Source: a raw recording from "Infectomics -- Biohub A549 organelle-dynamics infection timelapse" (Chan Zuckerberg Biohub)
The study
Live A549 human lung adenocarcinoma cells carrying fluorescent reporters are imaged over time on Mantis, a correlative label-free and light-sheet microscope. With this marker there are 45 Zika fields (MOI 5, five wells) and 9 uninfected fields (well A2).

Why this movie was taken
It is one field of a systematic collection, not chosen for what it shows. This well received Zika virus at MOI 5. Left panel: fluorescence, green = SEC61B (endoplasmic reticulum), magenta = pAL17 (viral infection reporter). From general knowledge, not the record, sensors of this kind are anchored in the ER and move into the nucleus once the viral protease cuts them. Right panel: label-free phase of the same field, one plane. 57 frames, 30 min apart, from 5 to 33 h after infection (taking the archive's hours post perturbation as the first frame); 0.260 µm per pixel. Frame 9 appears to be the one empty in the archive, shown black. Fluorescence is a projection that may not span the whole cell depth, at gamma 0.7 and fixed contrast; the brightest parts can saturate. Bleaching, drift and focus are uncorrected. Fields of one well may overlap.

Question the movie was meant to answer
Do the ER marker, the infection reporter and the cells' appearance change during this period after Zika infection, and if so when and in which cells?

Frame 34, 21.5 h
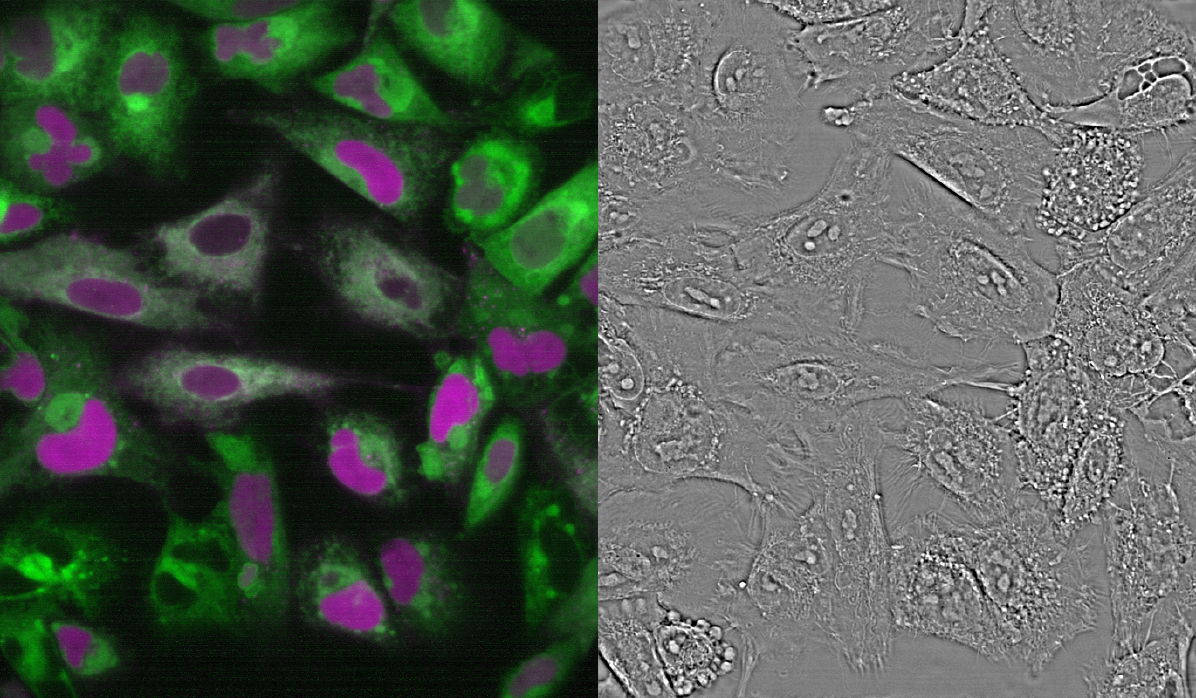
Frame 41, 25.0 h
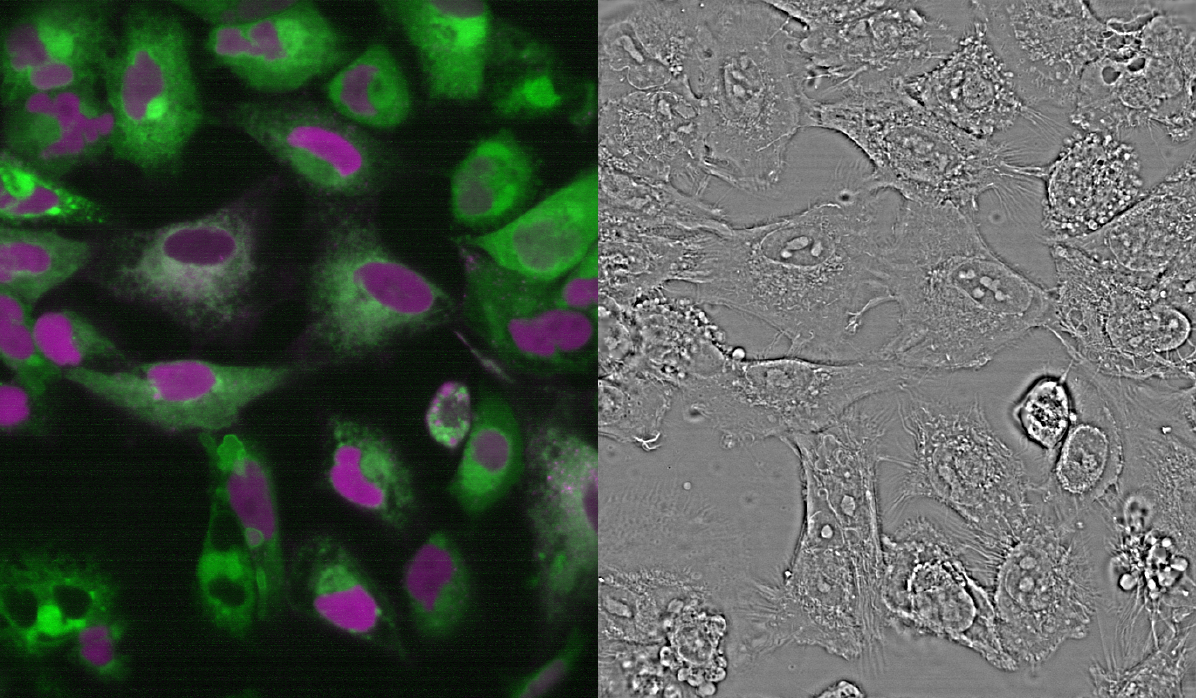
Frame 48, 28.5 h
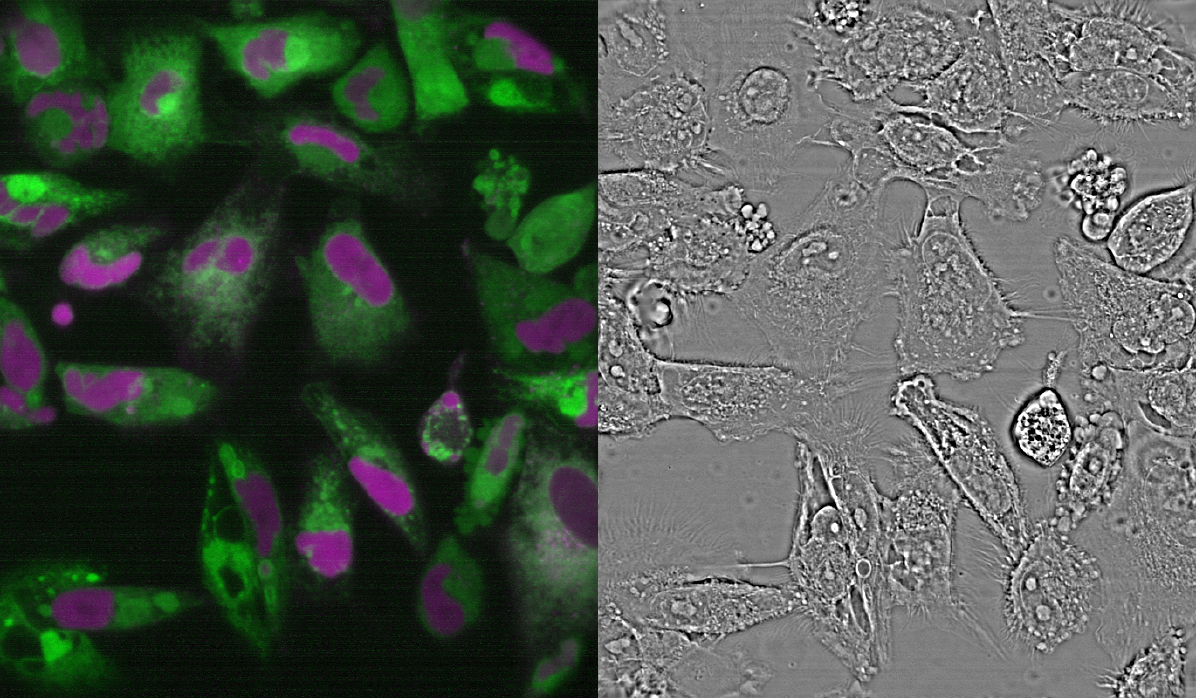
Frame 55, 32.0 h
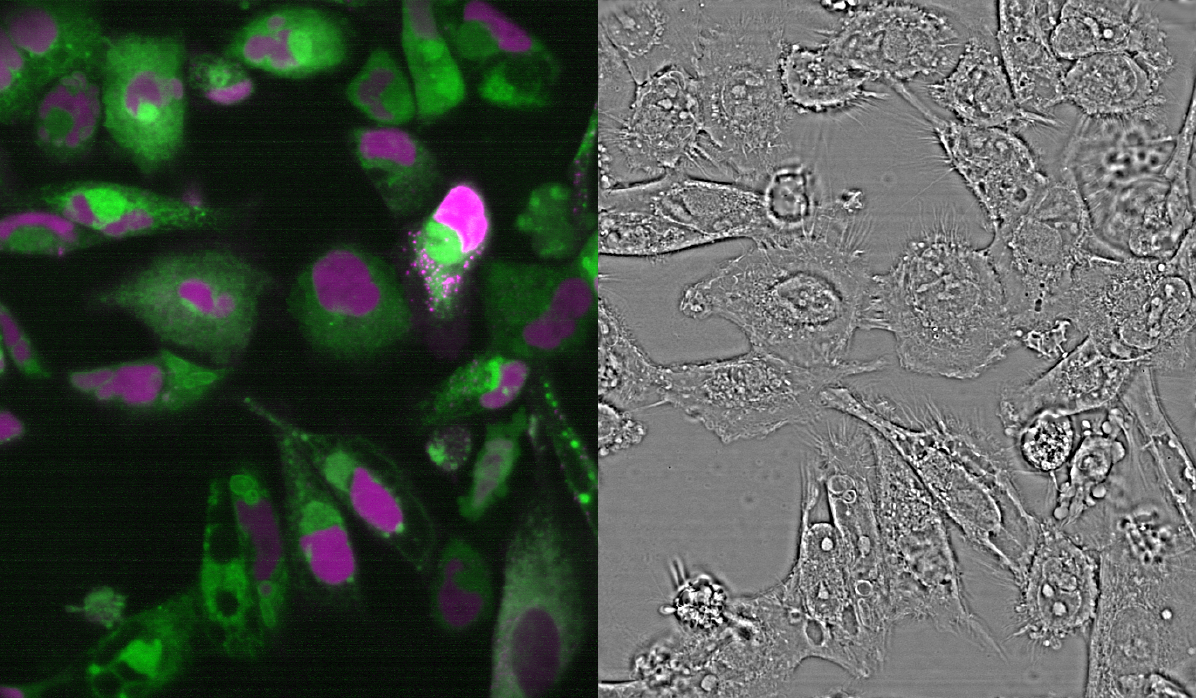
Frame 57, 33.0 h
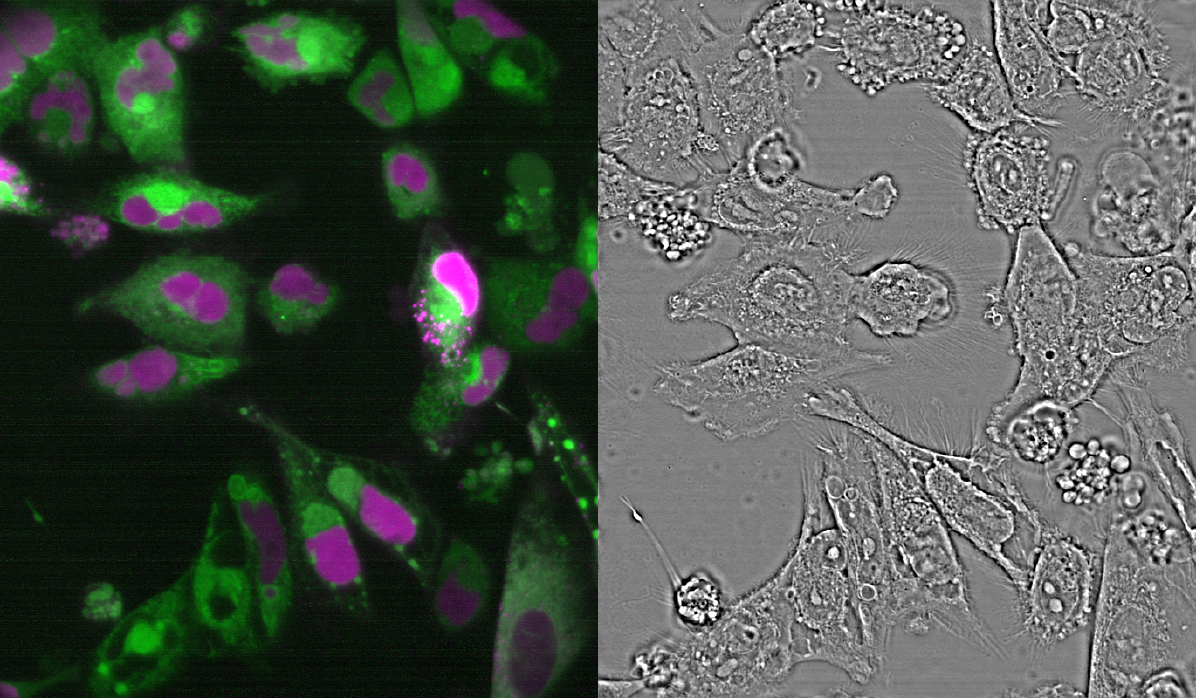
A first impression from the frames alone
Late arrivals look brighter than residents and may expose illumination-driven fading. Seen: after about 26 h, three cells enter from the right. One has by far the strongest nuclear reporter and many reporter puncta. One has an unusually bright SEC61B crescent. One still shows clear reporter over its ER. Residents have by then lost most puncta and cytoplasmic reporter. A thin process carrying both markers, seen at 24-25 h near the same side, is also much brighter than residents. Inference: these cells may have spent the earlier hours outside the illuminated field and so bleached less, instead of all being high expressers. If so, the falling ER reporter in residents mixes sensor cleavage with photobleaching, true nuclear gains are underestimated, and the bright migrating cell is not necessarily the most infected. The notes considered only high expression or advanced infection.

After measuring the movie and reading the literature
Reporter dims without virus; newcomers rarely brighter
The infection reporter and the ER marker also lost brightness during the first ten hours of filming in the uninfected well, so dimming alone does not mean infection; cells arriving late were not consistently brighter than those already in view, so they do not show that the lamp caused the dimming.

What could not be tested comes first. No unlit field, calibration or neighbouring B4 field was available, so neither the cause of the fading nor the earlier exposure of the named cells is known.

The reporter is thought to sit on the ER until the viral protease frees it to enter the nucleus, so loss of ER reporter is easily read as cleavage. The first reader warned that part of it may be fading, exposed by late arrivals.

One of the three arrivals is exceptional: a cell entering at frames 49-51 whose nucleus is mostly clipped, while others have a median near 0.3. The SEC61B crescent is dimmer than resident peaks, and the reticulate cell is at about the field average, keeping ER reporter but not bright. Counting patches of newly entered tissue, only 8 of 21 exceed the resident mean reporter, and without the brightest cell the mean excess vanishes.

The warning about fading survives. In the uninfected well, over the first 10 h and with little change in cell area, total reporter fell 39-44% and total SEC61B 27-31%. Locally matched tissue fell by about 2-3.5% per frame until about 17 h and then levelled off. Reporter puncta also disappeared from uninfected residents. Later the control totals partly recover with growth, and SEC61B ends above its start, so this is not a simple continuous decay. Dimming or loss of puncta alone should not be scored as infection; reporter-filled nuclei, not seen in the control sheets, remain informative.

Whether light caused it is unsettled. The control fields overlap in steps of 124 px. Reporter loss was slower under single than triple coverage (p=0.046), outer edges kept more reporter and tissue that had entered the control mosaic over 15 h earlier was brighter than residents: all favour exposure. Against it, SEC61B loss did not depend on coverage, and recent control entrants were no brighter than residents (11 of 23 patches). Patches over twice the resident mean were 10 of 56 in three Zika fields and 1 of 23 in control, too few and too unreplicated for a claim about infection or motility.

The fluorescence is a projection that may not span the cells, so flattening, spreading or focus could contribute to dimming in all wells. Early clipping would make the early loss look smaller, and late clipping hides whether the bright entrant fades.

No paper accompanies the data. The nearest opened work corrects bleaching generally; published reporters use ratios. The finding is an ordinary but useful caution.

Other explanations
1. Entrants escaped illumination (first reader), about 25% as main cause. For: control reporter loss is 2.4% per frame under single row coverage against 3.5% under triple over f1-25 (difference 1.16 +/- 0.51, p=0.046, uncorrected); outer mosaic edges kept reporter (late/early 0.85, 1.00) while inner edges were 0.34, 0.40, 0.41, 0.58 (different cells); tissue that entered the control mosaic more than 15 h earlier is brighter than residents (0.152 vs 0.100); punctate control entrants fade after entry (0.73 to 0.40 in a regional track); the bright entrant's total resembles an unfaded cell. Against: recent control entrants are not brighter (0.095 vs 0.100; 11 of 23); SEC61B loss shows no coverage dependence (p=0.50); reporter dependence is absent in f25-41; tissue 6-15 h after entry in the main movie is dimmer than residents (0.046). Light spill beyond a field would weaken all these tests.
2. Drift, focus or medium change: shared wiggles across wells; cannot alone separate neighbours in one frame. Plausible share of (a).
3. Rounding concentrating signal: nucleus of 2000-2400 px is of ordinary area. About 10%.
4. Edge shading: the same control cells agree within about 14% between fields. Under 5%.

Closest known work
Nearest opened: PMC7871415 (passages), a bleach-correction tool. Same: intensity decay in time-lapse, and a warning that relocalising signal breaks a correction. Differs: no infection, no entrants. PMC9640912 (passages opened): ER-anchored flavivirus reporter in live DENV infection; nuclear reporter normalised to ER signal; reports rising ER signal. PMC5850402 (passages opened): Zika reporter in A549, nuclear/total ratio; no bleaching passage returned. PMC10754076 (not opened, abstract only): ER clustering in flavivirus infection. Left as new: only the size of the fading in this particular dataset.

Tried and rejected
My first reading, that entrants exceed residents in Zika but not control wells, was narrowed: in the main movie it rested on one cell and the patch counts do not separate the conditions well. Without the brightest entrant A4 and B3 keep a small excess (0.108/0.095, 0.139/0.121), but dropping the brightest biases this downward. Foreground mean alone overstates late control fading because cells spread and multiply; totals are now given. Automatic tracks of the main bright entrant and of the control f1 entrant failed or ran to the edge; clipping prevents a fade rate. A check crashed and was rerun as a check. Inner/outer edge ratios compare different cells.

